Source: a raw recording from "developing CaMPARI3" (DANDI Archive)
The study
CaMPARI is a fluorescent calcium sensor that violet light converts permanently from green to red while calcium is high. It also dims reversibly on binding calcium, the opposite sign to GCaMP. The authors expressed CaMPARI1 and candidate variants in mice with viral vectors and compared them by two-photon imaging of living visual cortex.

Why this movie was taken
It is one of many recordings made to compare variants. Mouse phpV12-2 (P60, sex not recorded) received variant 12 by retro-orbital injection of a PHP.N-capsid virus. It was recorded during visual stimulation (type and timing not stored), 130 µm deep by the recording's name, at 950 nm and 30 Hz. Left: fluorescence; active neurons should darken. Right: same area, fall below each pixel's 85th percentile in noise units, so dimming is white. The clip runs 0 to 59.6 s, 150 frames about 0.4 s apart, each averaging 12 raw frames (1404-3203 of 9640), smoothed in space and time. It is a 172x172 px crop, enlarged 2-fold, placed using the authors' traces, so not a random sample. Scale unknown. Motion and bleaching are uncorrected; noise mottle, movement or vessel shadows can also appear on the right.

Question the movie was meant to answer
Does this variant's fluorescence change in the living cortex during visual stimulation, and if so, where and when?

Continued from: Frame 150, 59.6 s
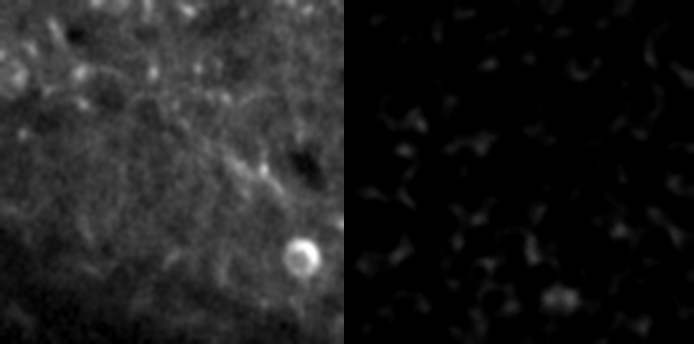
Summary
Firing neurons admit calcium through voltage-gated channels. The sensor's calmodulin binds it and the fluorophore dims, then brightens again as pumps and exchangers remove the calcium. In this patch of visual cortex, one ring-shaped soma at the upper left probably did this repeatedly. Its dimming grew from 6.0 to 8.4 s, by up to a tenth of its recorded brightness, and mostly cleared by 10.4 s. It returned from about 14.8 to 17.6 s, briefly near 22.4 s, from 30 to about 34 s, and again at 36.4 and 39.2 s. A weakly labelled cell in the lower tissue gave the cleanest single response, about 10% deep at 39.2 s, and gone by 43.2 s; the same spot probably responded more weakly near 9 s. The neuropil dimmed by only 1 to 2% in shared episodes peaking near 7, 14.5 and 31 s, with slighter dips between, which may be calcium in many axons and dendrites, blood absorption or tissue movement. The heavily loaded soma mostly followed its surroundings, apart from a shallow fall near 39 s. Activity was nearly absent around 52 to 57 s, before weak patches returned by 59.6 s.

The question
The movie answers this partly. The variant's fluorescence probably does change reversibly in living cortex, in two places. The lower cell darkens over its border at 39.2 s while its surroundings hold steady, and the upper-left soma dims as a whole ring at 8.4, 16.4, 32.0 and 36.4 s and is bright at 28.8, 54.4 and 59.6 s. The tissue does not shift sideways and brightens slightly overall, so lateral movement and bleaching do not explain these changes; a local change in depth is not excluded. In another recording from the same mouse, a soma dimmed by about 14% and recovered while its neuropil fell by no more than 3%. The neuropil's meshes are weaker support, because gratings also lower the fluorescence of calcium-blind GFP in visual cortex [PMC12119086]. Without stimulus times, no response can be called visual, and one variant alone cannot be ranked.

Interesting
1. The upper-left soma usually peaks about 1 s after the neuropil and outlasts it. Shared input could recruit its spikes, or its larger volume could clear calcium more slowly. Moderate confidence in the lag, low in the cause. Motion-corrected imaging with simultaneous electrical recording of spikes would separate neuronal timing from sensor kinetics.

2. The heavily loaded soma responds little. Only near 39 s does it fall below its surroundings for several seconds, by about 3% over both centre and rim. It could be poorly tuned to the stimulus, or its abundant sensor could buffer calcium and blunt the change. Fairly sure that the change is small, unsure why. Evoking known spike numbers in cells of differing brightness would test this; nuclear sensor or poor morphology would suggest ill health.

3. The upper-left soma's rises begin about 8 s apart until 30 s, with an extra one at 36 s, and both episodes of the lower cell fit the same rhythm; the neuropil follows it poorly. Published CaMPARI recordings from this cortex used 4 s gratings in eight directions, each followed by 4 or 8 s of grey, five times over [PMC9871923]. With 4 s of grey that lasts 320 s, close to the 321 s recorded here, so stimulus pacing is plausible. Low to moderate confidence: of five other recordings examined, not all dim at the same point of an 8 s cycle. Aligning the full recording to stimulus, running and pupil traces, with a calcium-insensitive second fluorophore as a control for movement and blood, would decide.

